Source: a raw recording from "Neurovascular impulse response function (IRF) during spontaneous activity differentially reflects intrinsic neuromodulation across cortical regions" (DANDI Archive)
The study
The authors image the dorsal cortex of awake, head-fixed mice by wide-field microscopy during spontaneous activity, to ask whether coupling between neuronal activity and blood vessels depends on neuromodulation and arousal, and whether it differs across cortical regions.

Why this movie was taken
It is one of many such runs, not chosen for its content. Male Thy1-jRGECO1a mouse, 119 days old; no stimulus. One hemisphere, front up, midline at left (possibly mirrored); single cells not resolved. Four simultaneous panels of the same field, brighter meaning more, left to right: neuronal calcium (jRGECO1a, -3.1 to +10.5% dF/F), norepinephrine (GRAB-NE, -4.4 to +3.6% dF/F), total hemoglobin (blood volume, -2.1 to +4.9 uM), deoxyhemoglobin (-7.5 to +4.6 uM). All are changes from baseline, lightly smoothed; black is outside the brain mask. Vessel outlines or dimming in panels 1-2 can be artefacts. Excerpt of 37.4 s, 188 frames, about 0.2 s apart (two averaged per frame); motion and bleaching not corrected for this clip; scale not recorded. Pupil diameter (fraction of eye; run median 0.36): about 0.24 until 4.5 s, 0.36 by 6-7.5 s, about 0.5 at 10.5-16.5 s, then 0.42-0.51. Whisking bins 0.07-0.19 (run maximum 1.00).

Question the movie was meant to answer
How do calcium, norepinephrine, blood volume and deoxyhemoglobin change over time and across the cortex, and how do they relate to each other and to pupil size?

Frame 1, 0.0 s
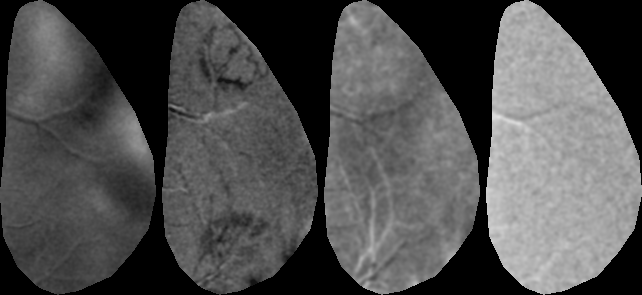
The mouse is in a low-arousal state: its pupil is small (about 0.24 of the eye, against a run median of 0.36), and GRAB-NE sits below baseline over most of the hemisphere, as expected if the locus coeruleus is releasing little norepinephrine.

Under Thy1, jRGECO1a is expressed mainly in excitatory pyramidal neurons, so its signal pools the spiking and dendritic calcium of large local populations. Locus coeruleus axons spread norepinephrine across the cortex. Active neurons normally dilate arterioles through neuronal, interneuron and astrocyte signals. Blood volume then rises within a second or two, and the inflow of oxygenated blood usually washes out deoxyhemoglobin. Norepinephrine can also constrict vessels directly, so the recording asks whether arousal alters this coupling, and where.

Cortical activity is now patchy. Neurons in the frontal cortex and in a lateral, probably somatosensory, territory are raised above baseline, while populations between and behind them are quieter, a pattern typical of spontaneous activity in quiet rest. Blood volume is near or slightly above baseline, most clearly along posterior surface vessels, and deoxyhemoglobin is almost uniform and slightly raised. The blood does not mirror the calcium patches, perhaps because it lags them. The vessel-shaped marks in GRAB-NE are probably absorption or motion, not local release.

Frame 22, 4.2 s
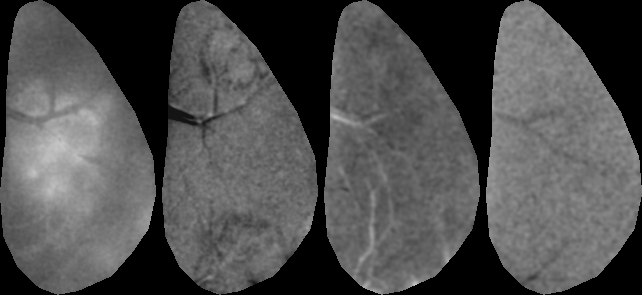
Pyramidal neurons across much of the hemisphere have just fired together. The earlier frontal and lateral patches fade within 0.4 s and only flicker near 1.4 s, leaving the cortex quiet at 2.0 s. A weaker rise in the central cortex comes and goes around 2.8 s. From 3.8 s jRGECO1a then climbs steeply in the medial and central territory, probably sensorimotor to parietal cortex, reaching about 5% by 4.2 s, with a smaller rise laterally and behind. Such a fast, broad rise suggests shared thalamic or cortico-cortical drive, perhaps the start of an arousal, though a spontaneous up-state would look similar.

The pupil is still small, and GRAB-NE is at most slightly higher, so the burst does not follow a large norepinephrine surge.

Blood volume has not yet responded over the active region, as expected given vascular delay. Around 2 s it dipped in the anterolateral cortex where calcium had been low, possibly a delayed response to that quiet, then recovered. Deoxyhemoglobin falls steadily and almost uniformly from 2.8 s, by nearly 3 uM, with little change in blood volume. That fall starts a second before the burst, so the burst cannot have caused it; more oxygenated arterial blood or faster flow could.

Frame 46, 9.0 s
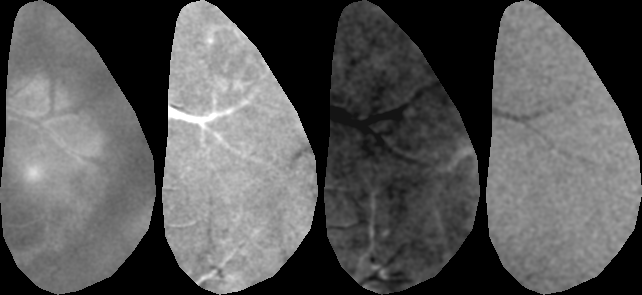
The mouse is becoming aroused, and its cortical vessels switch from filling to emptying. The pyramidal burst grows until about 5.2 s, spreading to the anterolateral cortex, and fades by about 7 s. Blood volume rises across the hemisphere by 5.0 s, with branching surface vessels, probably arterioles, standing out. That fits delayed dilation after the burst, although the rise extends beyond the active territory. Deoxyhemoglobin is lowest at 5.0-5.4 s, consistent with oxygenated inflow; it partly recovers by 6.6 s, then dips again by 8.0 s.

GRAB-NE, lowest at 5.0-5.2 s when the vessels fill, climbs from 5.4 s, most in frontal cortex, and is high nearly everywhere at 8.8-9.0 s. The pupil widens over the same period. By 7-8 s GRAB-NE is about 1.7% above its starting level although blood volume is almost the same, so hemoglobin absorption does not explain this rise and locus coeruleus release is likely. Blood volume falls frontally by 6.0 s, then everywhere after 8.0 s, while a lateral vessel stays raised. Noradrenergic constriction could explain this, but the loss of hemoglobin could exaggerate the last part of the GRAB-NE rise.

Neurons reactivate in a posterolateral patch at 7.4-8.2 s, then in medial, probably sensorimotor, patches by 8.6-9.0 s. Blood volume is low there despite the calcium, though its response may simply lag.

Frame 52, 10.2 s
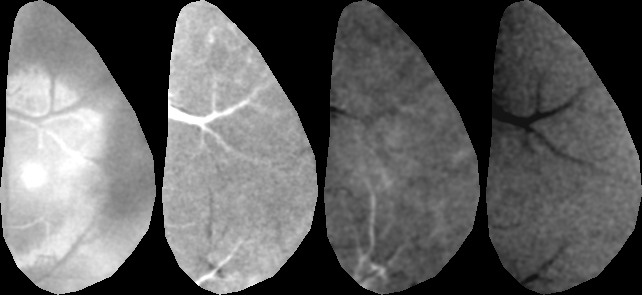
Pyramidal neurons in the medial and central cortex are firing together again, now in an aroused state. The patches present at 9.0 s weaken slightly, then the sensorimotor populations build from 9.6 to 10.0 s. At 10.2 s jRGECO1a jumps to about 9% across this territory and back toward probable visual cortex, while frontal and lateral cortex rise only to about 4-5%. That sharp lateral limit suggests a functional network sharing input, rather than uniform drive.

GRAB-NE eases by about 1% as blood returns at 9.8 s and is back at its 9.0 s level by 10.2 s, a dip that absorption could produce. The pupil is nearing 0.5, so norepinephrine may set the state without timing this burst. The vessel marks in GRAB-NE reverse within 0.2 s at 9.4-9.6 s, too fast for release and probably motion.

Blood volume recovers by 9.8 s and slips back to baseline by 10.2 s. Deoxyhemoglobin falls alongside it from 9.4 s, nearly everywhere and most along a midline-draining tree, probably veins, reaching its lowest level so far at 10.2 s. Both changes begin before the calcium jump, so they probably reflect earlier activity or arousal. With so little lasting filling, faster flow or better-oxygenated arterial blood may contribute; in other awake mice, respiration alone shifts cortical oxygenation [PMC6893036].

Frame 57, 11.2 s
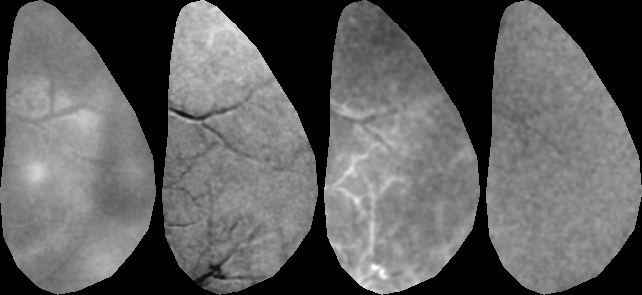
Pyramidal activity peaks and subsides, and the vessels of the active territory then begin to fill. At 10.4 s jRGECO1a rises further in posterior, probably visual, cortex and in an anterolateral sensorimotor patch. It fades fast by 10.8 s, although that patch and a medial focus stay raised, suggesting lingering local activity or slow calcium decay.

Blood volume climbs about 0.6-0.8 s after the peak: at 11.0-11.2 s a branching tree, probably dilating arterioles, stands out over central and posterior cortex. Frontal cortex, which joined the burst more weakly (about 5.5% against 9%), fills little. This regional match and delay support neurovascular coupling intact under arousal, though paired light and dark vessel edges at 11.0 s indicate some motion.

Deoxyhemoglobin returns toward baseline everywhere, including frontal cortex, so this is unlikely to be local oxygen use; washout from the new inflow is not yet visible.

GRAB-NE peaks at 10.6 s, just after calcium, at about 2% in frontal cortex. That could be a brief norepinephrine pulse accompanying the burst, though jRGECO1a leaks a few percent into the green channel in a similar system [PMC11177117]. It falls centrally and posteriorly at 11.2 s along vessels that are filling, so absorption probably causes much of that fall; frontal GRAB-NE remains higher, and the pupil stays wide.

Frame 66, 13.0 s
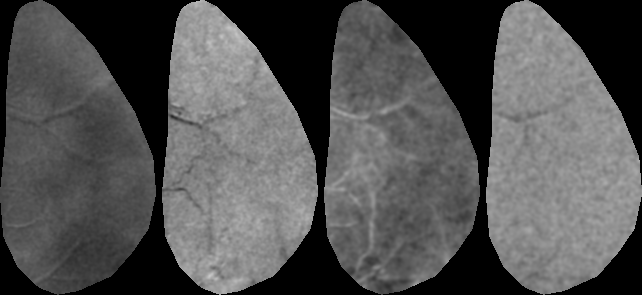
The vessels of the active territory complete a functional hyperemia: they fill, then empty as the neurons fall quiet. Blood volume peaks over medial, central and posterior cortex at 11.6 s, about 1.2 s after the calcium peak, and declines through 13.0 s, while frontal cortex responds much less. This strengthens the case for regional neurovascular coupling under arousal.

Washout now appears: deoxyhemoglobin dips at 11.6-11.8 s, most along midline-draining and posterior vessels, then returns to slightly above its 11.2 s level. The strongly filling medial tree barely appears in deoxyhemoglobin, fitting arterioles feeding fresher blood to veins, though motion may sharpen the vessels, especially at 12.4 s.

Pyramidal activity is mostly gone by 11.8 s, apart from a brief lateral rise and a weak medial, probably sensorimotor, one at 12.4 s; by 13.0 s it is low everywhere. GRAB-NE drops and recovers as the inverse of blood volume, supporting absorption. Its high frontal signal and the wide pupil suggest that noradrenergic tone persists.

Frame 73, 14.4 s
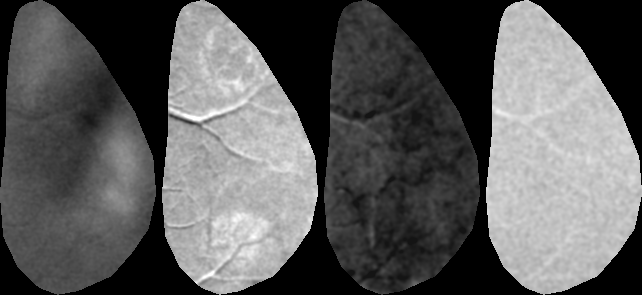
The cortical vessels now constrict across the hemisphere, probably under a new pulse of norepinephrine. From 13.4 s GRAB-NE rises in a frontolateral and a posterior patch that stay fixed and strengthen. These patches match no local blood-volume pattern, so absorption alone cannot explain them; uneven sensor expression may set their shape. The pupil remains wide.

Blood volume falls gently to 13.6 s, then sharply by 14.0 s. A winding tree in central cortex, probably arterioles, becomes darker than the surrounding tissue, fitting active narrowing; medial cortex empties less. Deoxyhemoglobin climbs everywhere, and by 14.4 s the midline-draining vein stands out raised, as expected when less oxygenated blood flows in. This revives the case for noradrenergic constriction.

Pyramidal neurons in lateral, probably somatosensory, cortex activate from 13.2 s and peak near 14.0 s, beside a strongly quiet anterolateral band. Their vessels have not filled after about a second, so constriction may be overriding local dilation, though a later response remains possible.

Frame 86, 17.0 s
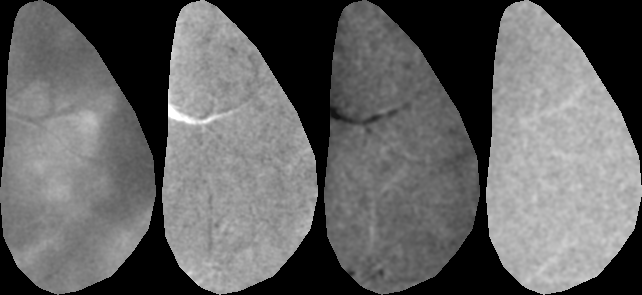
The cortex passes from constriction and neuronal quiet to refilling, and then to a new pyramidal burst. The lateral activity collapses by 14.8 s and calcium stays low, lowest centrally at 15.2 s. Activity recovers by 16.2 s, then jumps at 16.6 s across the medial-central territory of the 10.2 s burst, again with a sharp lateral limit, suggesting that the same network was recruited. By 17.0 s it subsides, leaving an anterolateral focus, while posterolateral neurons rise.

Deoxyhemoglobin peaks at 14.8-15.2 s, after blood volume bottoms, and the midline-draining veins stand out, consistent with slowed flow. Vessels refill at 15.2-15.6 s, including lateral cortex, and deoxyhemoglobin falls. This weakens my earlier idea that constriction overrode the lateral response, though the refilling is widespread.

GRAB-NE patches fade as blood returns, so absorption may contribute alongside norepinephrine clearance. GRAB-NE rises again by 16.6 s as volume falls. The opposite marks along the midline vein are probably absorption or motion. Volume recovers only slightly by 17.0 s; hyperemia to the new burst may still be building.

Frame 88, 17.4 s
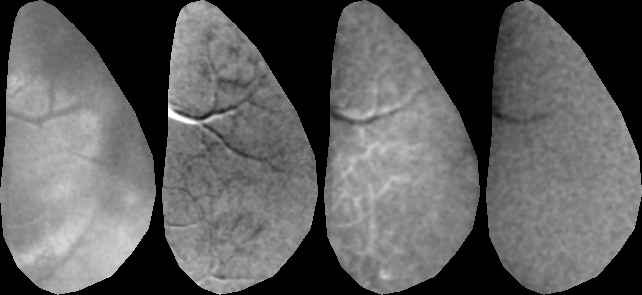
Vessels of the recently active territory now dilate, beginning a second functional hyperemia under arousal. Blood volume rises from 17.2 s and a branching tree, probably arterioles, fills across medial and central cortex by 17.4 s, about 0.6-0.8 s after the 16.6 s calcium jump. This repeats the delay and territory of the 10.2 s burst and supports regional neurovascular coupling; frontal cortex fills less.

Pyramidal activity resurges rather than continuing to subside: posterior, probably visual, and posterolateral populations rise at 17.2 s, then medial and central ones by 17.4 s, while frontal and far-lateral cortex stay low. These vessels are therefore answering the earlier burst.

Deoxyhemoglobin drops almost everywhere by 17.2 s, most in quiet frontomedial cortex and along the midline-draining vein. Washout may contribute, but this speed and place do not match local hyperemia, so motion or a global signal shift is possible. GRAB-NE falls centrally as vessels darken, probably absorption; frontomedially it stays high. Paired edges on the vein indicate motion.

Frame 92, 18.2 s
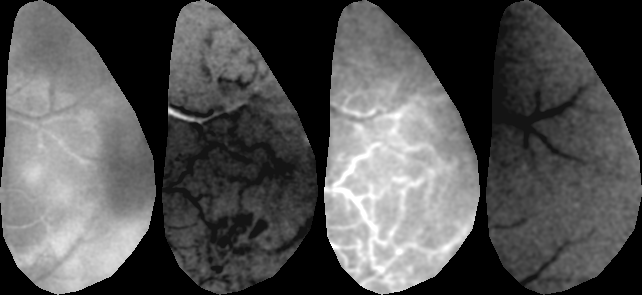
The cortex is in its strongest functional hyperemia so far. The central tree, probably arterioles, fills first at 17.4-17.6 s, followed by its medial trunk and posterior branches, and by 18.0 s the tissue between them is also full. Frontal cortex fills much less, supporting regional coupling, yet blood also enters lateral cortex while its neurons stay near baseline, so dilation spreads beyond the active network, perhaps along shared arterioles.

Pyramidal activity peaks at 17.6 s in medial and posterior populations and then eases, so two closely spaced bursts probably sum to drive this large response.

Deoxyhemoglobin falls progressively from 17.6 s in the midline-draining vein and its tributaries, then in posterior veins by 18.0-18.2 s. The filling arterioles do not appear there, as expected if fresh blood is flushing the veins. This persistence makes washout likelier than I suggested at 17.4 s, although the almost equal background fall over frontal cortex still points to an added global change.

GRAB-NE plunges along the swollen arterioles, so hemoglobin absorption probably dominates and norepinephrine cannot be read there; the pupil remains wide.

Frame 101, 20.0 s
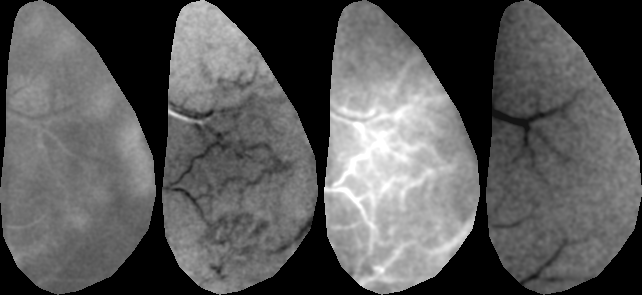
The medial-central network fires a third time, in its strongest burst so far, and prolongs the hyperemia before activity passes to lateral cortex. Calcium jumps at 18.4 s in medial and posterior populations and reaches about 10% at 18.6 s, so the easing at 18.2 s was only a pause. By 18.8 s posterior activity weakens, while medial and anterolateral sensorimotor foci persist to 19.4 s. Activity then collapses, earliest posteromedially. By 20.0 s far-lateral, probably somatosensory, neurons are the most active, having joined late and weakly; a similar lateral lead while central cortex was quiet appeared near 14 s and could reflect a separate network or inhibition.

Blood volume stays high through 19.2 s, then posterior vessels empty while anterior central ones fill more by 20.0 s. This forward shift follows the lingering anterior calcium by about a second, supporting local coupling, though motion near the midline-draining vein adds uncertainty.

That vein remains low in deoxyhemoglobin, consistent with continuing washout, but its tributaries begin to recover. GRAB-NE returns posteriorly as blood leaves, again fitting absorption; frontally it stays higher and the pupil wide, suggesting sustained arousal.

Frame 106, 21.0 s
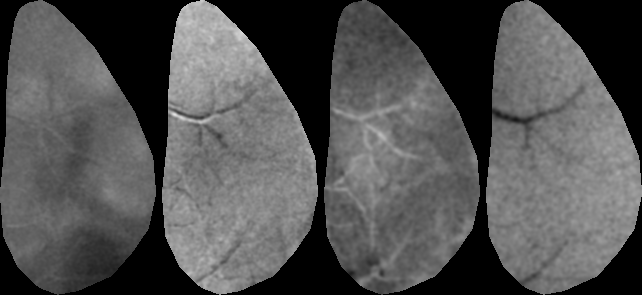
The hyperemia ends as the arterioles empty ahead of the veins. The winding central and medial arteriolar tree, strongly filled at 20.0 s, fades steadily and is faint by 21.0 s, while the midline-draining vein and a posterolateral tributary still hold extra blood. That order fits arteriolar constriction followed by slower venous emptying. The vein also remains low in deoxyhemoglobin, though less so, and tissue deoxyhemoglobin rises, so washout is ending.

Pyramidal drive had collapsed about a second earlier, which may suffice to explain the constriction; noradrenergic tone could add to it, since frontal vessels also empty. Lateral activity weakens more slowly, lasting to about 20.6 s, without visible local filling so far. Posterior, probably visual, populations fall below baseline by 20.8 s and central ones return nearly to it, while a posterolateral patch begins to recover at 21.0 s.

GRAB-NE dips abruptly at 20.2 s although blood volume is not rising, so absorption alone does not explain that dip. Its later recovery, as arteriolar marks vanish, fits less absorption and does not require new release.

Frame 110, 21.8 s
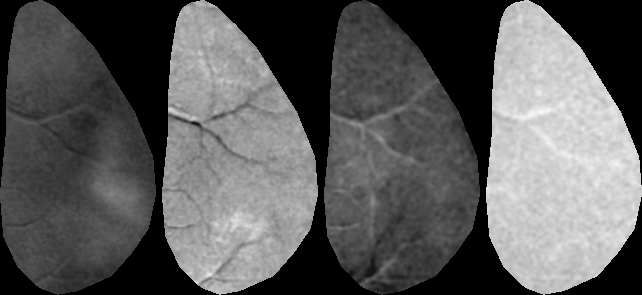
The hemisphere swings from washout to undershoot: inflow probably falls below what the tissue needs, so less oxygenated blood reaches the veins. Blood volume drops further in lateral and posterior cortex, where a branching tree, probably constricted arterioles, darkens by 21.8 s, while the veins stay filled. Deoxyhemoglobin climbs everywhere from 21.0 s at about 5 uM per second, passing baseline by 21.6 s. A posterolateral tributary turns from low to raised by 21.6 s, and the lateral trunk follows at 21.8 s while its midline end still lags, fitting drainage toward the midline. The near-identical background rise in every region suggests a global change as well, such as a swing in arterial oxygenation.

Pyramidal activity condenses into the posterolateral, probably somatosensory, patch from 21.2 s, as other populations become quiet; hemoglobin absorption may deepen that dimming, since veins now darken in jRGECO1a. No local filling is visible yet.

GRAB-NE brightens broadly, and a posterior patch like that near 14 s reappears from 21.4 s. This repeated combination supports noradrenergic constriction, though the patch partly overlaps emptied cortex, so absorption may contribute.

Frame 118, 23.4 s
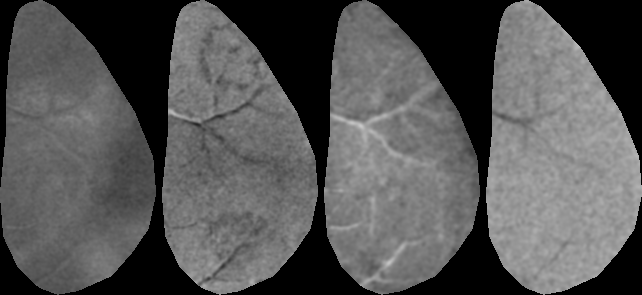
The cortex reaches the depth of its undershoot and then reperfuses. Deoxyhemoglobin peaks at 22.4 s in the midline-draining vein and its tributaries, falls by 22.8 s, and by 23.2-23.4 s the vein is slightly low. Blood volume recovers from 22.0-22.4 s, before that fall, and the dark posterior tree fades, fitting arterioles that reopen and send fresher blood to the veins. The near-uniform swing may include a global signal shift.

The posterolateral pyramidal patch collapses by 22.0 s. Lateral vessels refill about a second after its activity, but frontal cortex refills too, so local coupling cannot be isolated. Calcium is lowest at 22.4 s, with the deoxyhemoglobin peak, so absorption probably deepens that low. By 23.4 s medial and anterolateral, probably sensorimotor, neurons recover while lateral ones are quiet.

GRAB-NE declines, and its posterior patch inverts to darker than its surroundings. Norepinephrine clearance and returning blood could both contribute; the fixed location favours uneven sensor expression or a local optical effect, weakening the patch as evidence for noradrenergic constriction.

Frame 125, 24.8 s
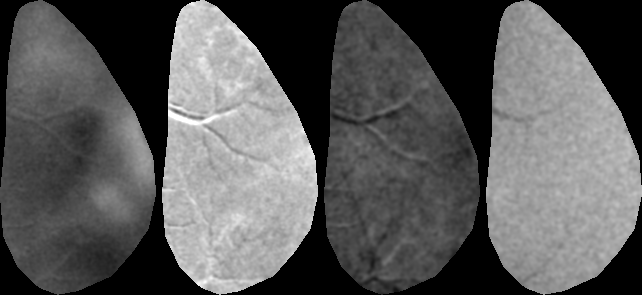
The hemisphere empties of blood again under a renewed norepinephrine rise, the third such pairing after those near 14 and 21.8 s. GRAB-NE starts to climb from 23.4 s, most in frontal cortex, while blood volume is still edging up. Blood volume holds until 23.8 s, falls at 24.0 s in frontal and lateral cortex, then everywhere by 24.4 s, where a posterior tree, probably constricting arterioles, turns dark. GRAB-NE continues upward, unevenly, to 24.8 s although blood volume has nearly levelled off. A rise that begins before the emptying and outlasts it is hard to explain by absorption alone, so release is likelier. Still, GRAB-NE jumps by up to 1% between neighbouring moments, and the midline vein's paired edges show motion.

The sensorimotor recovery at 23.4 s fails to become a burst. Instead a posterolateral, probably somatosensory, patch activates from 24.4 s, joined by far-lateral and frontal neurons at 24.8 s, while anterolateral and posterior populations become deeply quiet. This again suggests separate or competing networks; no local filling is visible yet.

Deoxyhemoglobin has only begun to rise, and the midline vein's lowered signal fades, as expected if venous oxygenation lags inflow.

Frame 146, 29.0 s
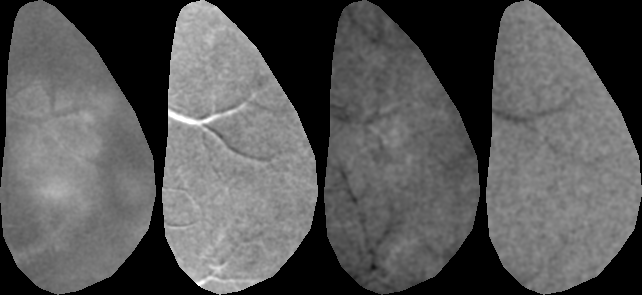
The cortex completes the emptying that began at 24 s, reperfuses, and then its medial-central pyramidal network fires again. The far-lateral activity stops within 0.2 s, and the posterolateral patch follows by 25.6 s. Blood volume is lowest at 25.0 s and stays low to 25.8 s, when deoxyhemoglobin peaks, most in the midline-draining vein and its tributaries, consistent with reduced inflow. Blood returns by 26.2 s and the vein turns low by 26.8 s, as washout predicts, though the near-uniform swing may include a global shift.

GRAB-NE's frontolateral and posterior patches return by 25.2 s, fade as blood returns, and are dark at 26.6 s. Blood volume is not different in the patches, so absorption alone does not explain their contrast. When blood volume falls again at 27.6 s, to about its 24.8 s level, GRAB-NE rebounds only partly, so the earlier rise probably included some release.

Neurons activate in an anterolateral, probably sensorimotor, focus and medially by 28.4 s; activity is strongest in posteromedial, probably parietal, cortex by 29.0 s, while frontal and far-lateral populations stay lower. Faint filling now appears near the first focus, perhaps early hyperemia, but a posteromedial tree, probably arterioles, remains dark, so any response there is still pending.

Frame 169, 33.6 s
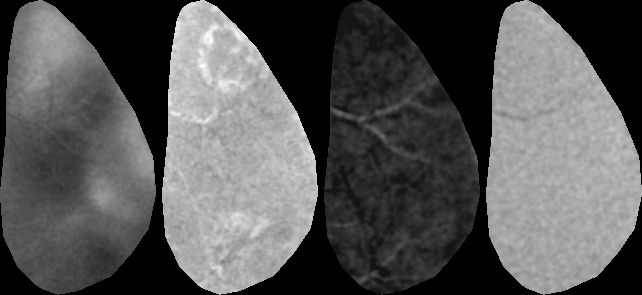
The medial-central pyramidal network builds to a burst about as strong as the first one at 4-5 s, gains only a brief, modest hyperemia, then gives way to other populations as the hemisphere empties. Activity spreads forward by 29.8 s and is strongest at 30.6 s in the anterolateral, probably sensorimotor, focus, beside a much less active lateral band. It subsides by 31.2 s, rebounds weakly at 32.2 s and is gone by 32.8 s. From 33.4 s frontal, far-lateral and posterolateral neurons are raised while central ones are near baseline, suggesting a separate, perhaps competing, network.

Blood fills anterolateral-central tissue by 30.6 s, too early to answer that peak, so it probably follows the build-up; it tops out at 31.0 s and the arteriolar tree barely stands out. By 32.0 s filling is largely confined to veins, and the response expected posteromedially at 29.0 s stays weak. Coupling therefore varies between bursts, perhaps damped by noradrenergic tone.

Deoxyhemoglobin in the midline-draining vein is lowest near 30.8 s, consistent with washout, then rises broadly. By 33.6 s blood volume plunges, veins emptying last, as GRAB-NE rises, suggesting constriction; its frontolateral patch is ring-shaped, which favours a local optical or expression effect.

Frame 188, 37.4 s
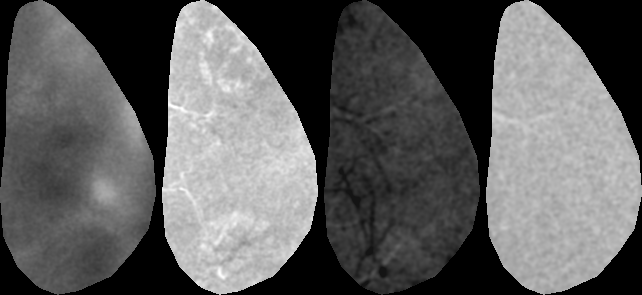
The cortex passes through two undershoots with only partial reperfusion, then ends the recording poorly filled and with its medial-central network quiet. After the plunge at 33.6-34.0 s, deoxyhemoglobin peaks at 34.4 s. The midline-draining vein and its tributaries stand out most at 34.8 s, when blood volume is already recovering, as expected if veins still carry blood desaturated during low inflow. By 35.4 s that signal has cleared, consistent with fresher inflow. Blood volume then falls again by 35.6 s and a smaller deoxyhemoglobin rise follows at 36.0-36.4 s, the vein lagging once more.

Far-lateral neurons fall silent by 33.8 s and posterolateral, probably somatosensory, ones by 34.4 s. Both reactivate at 35.0-35.4 s, fade by 36.2 s and return strongly at 37.4 s. No matching local filling is clear. Calcium is low at 34.4-34.8 s, with dark veins, so absorption probably deepens it. The central and medial arteriolar tree remains dark, fitting weak drive there, though constriction could contribute.

GRAB-NE reaches its highest level, about 2.3%, at 34.4 s, when blood has already begun to return, so absorption alone does not set that peak. It then falls by 34.8 s and is high again at 37.4 s with the same patches. The wide pupil supports sustained arousal, but does not separate noradrenergic constriction from low neuronal drive.

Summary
Pyramidal neurons fire in network bursts, arterioles of the active territory dilate about a second later, and fresh blood washes deoxyhemoglobin from veins; arousal adds norepinephrine, which may constrict vessels. The mouse began in low arousal, with a small pupil and low GRAB-NE. A broad burst from 4 s, peaking near 5.2 s, was joined by widespread filling at 5.0 s. GRAB-NE and pupil then rose together, and blood volume fell by 9.0 s. The medial-central network burst at 10.2 s and its vessels filled, peaking at 11.6 s. Three closely spaced bursts (16.6, 17.4-17.6 and, strongest, 18.6 s) produced the largest hyperemia, with the midline-draining vein strongly washed out by 18.2 s. Arterioles emptied before veins by 21.0 s. Hemisphere-wide emptying, with GRAB-NE rising and deoxyhemoglobin following, occurred near 14, 21.8, 24.8 and 33.6 s. A burst at 30.6 s, similar in size to the first, gained only brief, modest filling. At the end vessels were poorly filled, GRAB-NE high, and mainly lateral neurons active.

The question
Partly. In central cortex calcium led blood volume by about 0.8 s (r = 0.71 over the clip); frontal cortex was barely coupled (r = 0.25). Venous deoxyhemoglobin fell after filling (11.6, 18.2 s), but its background swung almost identically in every region and sometimes fell before the burst (2.8-4.2, 9.4-10.2 s), so a global change in blood oxygenation is probably added; respiration can cause one [PMC6893036]. Coupling was imperfect: lateral cortex filled at 18.2 s with its neurons near baseline, and the 30.6 s burst gained little. GRAB-NE followed the pupil over the whole clip (r = 0.71), mainly through the first 9 s; afterwards the relation was weak (r = 0.21). GRAB-NE mirrored blood volume (r = -0.68) with no clear lead, and as steeply in single vessels as in the whole field, which favours absorption as a large part of its fast swings over constriction by norepinephrine. Its rise of about 1.7% by 7-8 s at nearly unchanged blood volume best suggests release; the climb from 23.4 s, begun before emptying, is weaker evidence. With one low-arousal burst, the movie cannot show whether norepinephrine changes coupling.

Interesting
1. Lateral, probably somatosensory, neurons had brief events of their own, often with frontal cortex, while medial-central cortex was quiet (14.0, 24.8, 33.4, 37.4 s), and joined its bursts only weakly. Overall they still rose and fell together (r about 0.74), so this is a separate network more clearly than an opposed one. Moderately sure of the pattern, unsure of the cause; test with correlations over many runs after hemodynamic correction and against face movement, then silence one territory optogenetically.

2. Global emptying and refilling recurred every few seconds without a matching global burst. It could reflect locus coeruleus pulses, systemic blood pressure, respiration or vasomotion. Fairly sure it recurs, unsure of a rhythm; record blood pressure and respiration, and block adrenergic receptors locally.

3. Fixed frontolateral and posterior GRAB-NE patches invert, dark at 0.0 and 23.4 s and bright at 37.4 s. They follow whole-field GRAB-NE closely (r about 0.9) though blood volume there differs little from the surround, return at the same sites in other recordings of this mouse, and have counterparts of another shape in a second GRAB-NE mouse. That fits uneven sensor expression, perhaps around injection sites, enlarging changes of either sign; a local optical effect is less likely. Confident of the fixed location, fairly sure of expression; compare with expression maps and a norepinephrine-insensitive mutant sensor.

